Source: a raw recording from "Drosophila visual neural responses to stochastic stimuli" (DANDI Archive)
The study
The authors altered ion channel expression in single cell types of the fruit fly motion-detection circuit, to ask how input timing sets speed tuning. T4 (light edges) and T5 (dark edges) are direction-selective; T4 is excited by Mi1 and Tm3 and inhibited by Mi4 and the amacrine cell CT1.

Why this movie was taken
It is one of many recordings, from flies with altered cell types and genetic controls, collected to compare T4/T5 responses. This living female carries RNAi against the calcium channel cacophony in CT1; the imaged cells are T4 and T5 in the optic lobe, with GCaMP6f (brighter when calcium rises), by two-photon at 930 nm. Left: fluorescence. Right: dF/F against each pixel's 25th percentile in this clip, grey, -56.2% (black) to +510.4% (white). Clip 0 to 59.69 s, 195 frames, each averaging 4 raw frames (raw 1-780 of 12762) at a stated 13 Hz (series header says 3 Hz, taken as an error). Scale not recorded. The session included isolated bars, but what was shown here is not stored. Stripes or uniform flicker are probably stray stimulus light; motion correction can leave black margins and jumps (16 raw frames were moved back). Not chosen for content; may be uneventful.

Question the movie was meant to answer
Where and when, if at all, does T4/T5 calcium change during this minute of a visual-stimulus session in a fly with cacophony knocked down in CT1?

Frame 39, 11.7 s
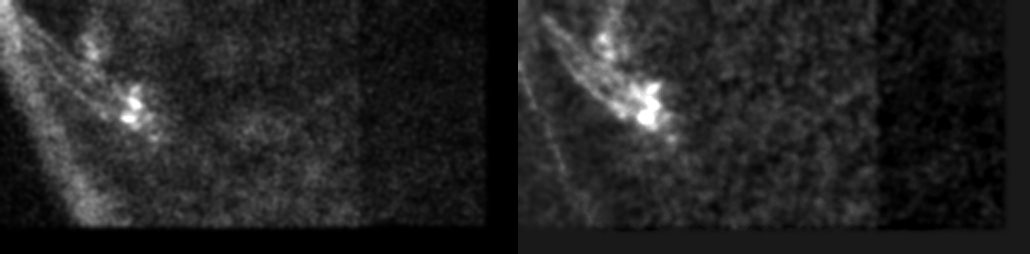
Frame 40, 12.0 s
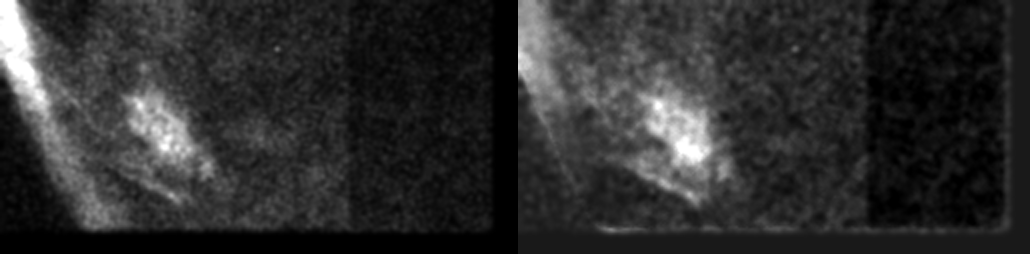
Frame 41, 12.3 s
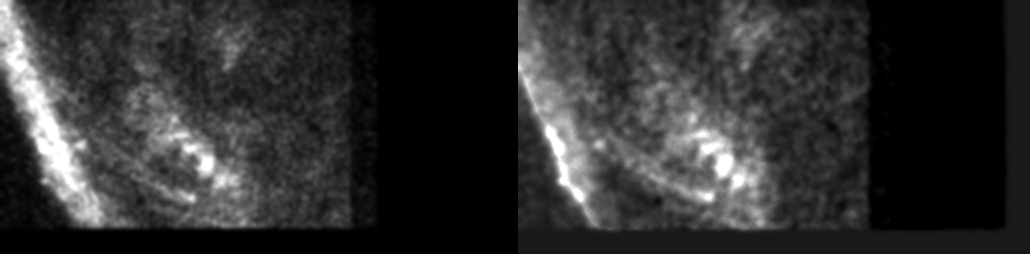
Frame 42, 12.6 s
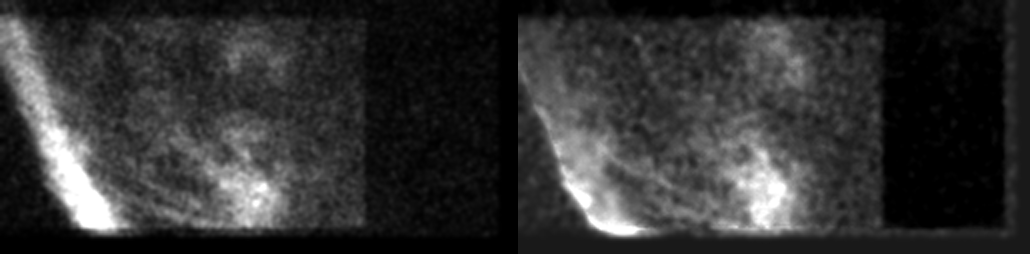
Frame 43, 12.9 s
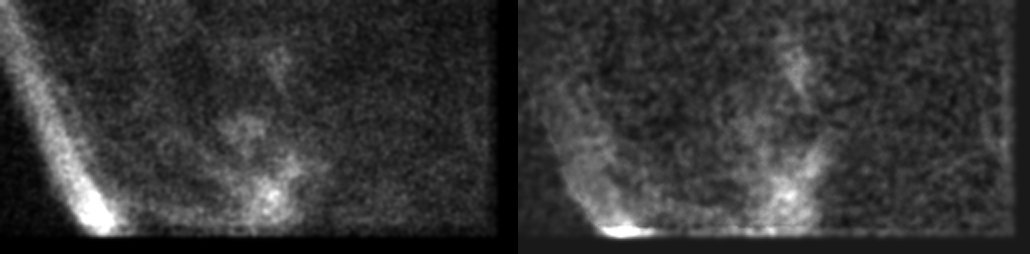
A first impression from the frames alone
Opposite sweeps light different, nested curved tracks, as stacked direction-selective layers would. Frames: the 12-13.5 s wave follows an outer U. It goes down near the band, reaches the lower border at 12.6-12.9 s, then climbs away from it, while a second row advances along an inner arc. The reverse wave at 34.5-35.4 s does not retrace either row. At matching distances from the band its clusters lie clearly above the outer row (compare 34.5 s with 12.6-12.9 s, and 35.1 s with 12.0 s) and below the inner one. The offset is several times larger than the shift of the tissue border between these frames. Known from other work: T4/T5 axons end in four lobula plate layers tuned to different directions. Inference: the tracks are different layers seen in one plane, so direction selectivity is readable from position alone, and survives in this CT1-knockdown fly. The notes described reversal along one map and missed that the path itself changes.

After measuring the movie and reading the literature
Opposite sweeps light separate layers of motion neurons
When calcium activity sweeps one way across this fly's motion-detecting nerve endings it follows one curved row, and when it sweeps back it mostly follows a row further in, as expected from the textbook layers of direction-tuned T4 and T5 cells; control flies show such rows too.

Three tests could not be run: there is no stimulus log, no layer marker, and only the first minute of the recording. One test came out against the claim: in this fly the inner row is not selective on held-out waves (0.47 versus 0.50 dF/F).

What is seen is a real change of path. The bright edge band, probably medulla layer 10 with the T4 dendrites (inference), lights top to bottom at 12-13 s and back at 34.5-36 s. Measured across the curve, clusters of the forward waves at 12 and 24 s stay within 8 px of one outer row in 12 of 12 frames. Clusters of the 35 s reverse wave lie 9-30 px inward in 7 of 8 frames, and those of the 47 s wave 22-50 px inward in 6 of 6. The separation is the same with or without registration (about 20 px), so tissue motion of at most 5 px does not explain it. It depends on the projection, falling to about 10 px and 8 of 16 columns with the mean; the split is partial.

Positions matched on the band first gave 17-29 px. Part of that is timing: terminals light before the band in the 12 s wave, which displaces clusters along the row. The across-row part is 9-27 px at 4 of 4 positions.

The outer row passes an independent test. Pixels chosen on the 12 and 35 s waves respond 1.31 at 24 s and 0.18 at 47 s. The 47 s wave, however, runs further in than the 35 s wave, so these two are not shown to share a row here.

Clear stacked rows appear in 3 of 5 other flies, 1 knockdown and 2 controls. Another knockdown fly has the opposite order, and one control is borderline. On held-out waves both rows hold clearly in 4 of 6 flies. The CT1 knockdown therefore does not create the pattern.

The best explanation is lobula plate layers of opposite preferred direction. This is inferred, and so is the idea that 12 and 35 s are ON edges and 24 and 47 s OFF edges; the band supports it in some flies better than others. That position depends on sweep direction in this CT1-RNAi fly is shown; that its selectivity is normal is not.

A review reports a different cardinal direction in each lobula plate layer, equally for T4 and T5 (PMC7069908), and PMC5047565 images the sublayers. The source paper could not be opened. What is left as new is small: such rows are visible in 2 of 3 flies labelled CT1 cacophony RNAi.

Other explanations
1. Time offset between band and terminals along one shared map (about 3% as the whole cause). For: it is real. Terminals light before the band in the 12 s wave, and the along-row component of the matched displacement (-1.5 to -23.9 px) has the sign this predicts. Against: it cannot produce the across-row component (9-27 px) nor the row separation measured without the band clock.

2. Tissue shift or refocus (about 3%). For: shifts up to 5 px in these frames; registration along the slanted band is poorly constrained. Against: the separation is the same with and without registration (19.6 and 20.9 px), and forward-type waves at 12 and 24 s share a row while reverse-type waves at 35 and 47 s do not use it. A change of focus at exactly those times in several flies is unlikely.

3. ON versus OFF, or T4 versus T5, instead of direction (about 2%). Against: 12 and 35 s both light the band strongly but use different rows; 12 and 24 s differ in band response but share a row.

4. The two sweeps differed in something other than direction, such as elevation or extent, or lit different cell parts (about 4%). Cannot be excluded without the log; the non-retraced 47 s wave keeps this open.

5. CT1 knockdown effect (under 1%). Against: present in 2 controls.

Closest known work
PMC7069908 (opened at passages), nearest: a review stating that Maisak et al. 2013 imaged T4/T5 with GCaMP5 during gratings in four cardinal directions and found a different direction in each lobula plate layer, equally with T4 and T5 drivers; T4 prefers ON and T5 OFF edges. Same: position in depth reports direction. Differs: gratings, no CT1 manipulation, no travelling wave.

PMC5047565 (opened at passages): T4/T5 terminals imaged with GCaMP; each cardinal direction activates specific lobula plate sublayers, 'as previously reported'. Differs: gratings, diagonal motion question.

PMC8371135 (opened at passages): CT1 supplies ON and OFF information to T5; the passages read show no layer map after CT1 knockdown.

PMC5582866 (abstract only): four T4 and four T5 subtypes with cardinal tuning.

Left as new: only that such rows are visible in flies labelled CT1 cacophony RNAi (clear in 2 of 3 such flies, the main one included).

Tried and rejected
- 'Displacement of 17-29 px across the row' (my first reading): rejected. It mixed along-row and across-row parts; the across-row part is 9-27 px.
- 'The 47 s wave retraces the 35 s row': not shown in the main fly. In three other flies the two maps correlate 0.55-0.58.
- Shared pixels for all waves: rejected; 12 and 24 s maps correlate 0.76, 12 and 47 s -0.11, but 12 and 35 s still 0.33.
- Whole-row displacement from 35 to 47 s gave a poor fit (r=0.35) and was not used.
- Could projection, averaging or excerpting have made it? Maximum projection enlarges the separation (19.6 against 9.7 px with the mean), but it is present in single clip frames. Averaging 4 raw frames (0.31 s) smears the 12 s wave by roughly 20 px along x (inference from the speed), along rather than across the row. The black-margin jumps affect the right side, outside the compared area. Only the first 780 of 12762 raw frames were seen, so each sweep has little or no repeat.
- A faint arc further in, lit at 12 and 24 s, was left unassigned.

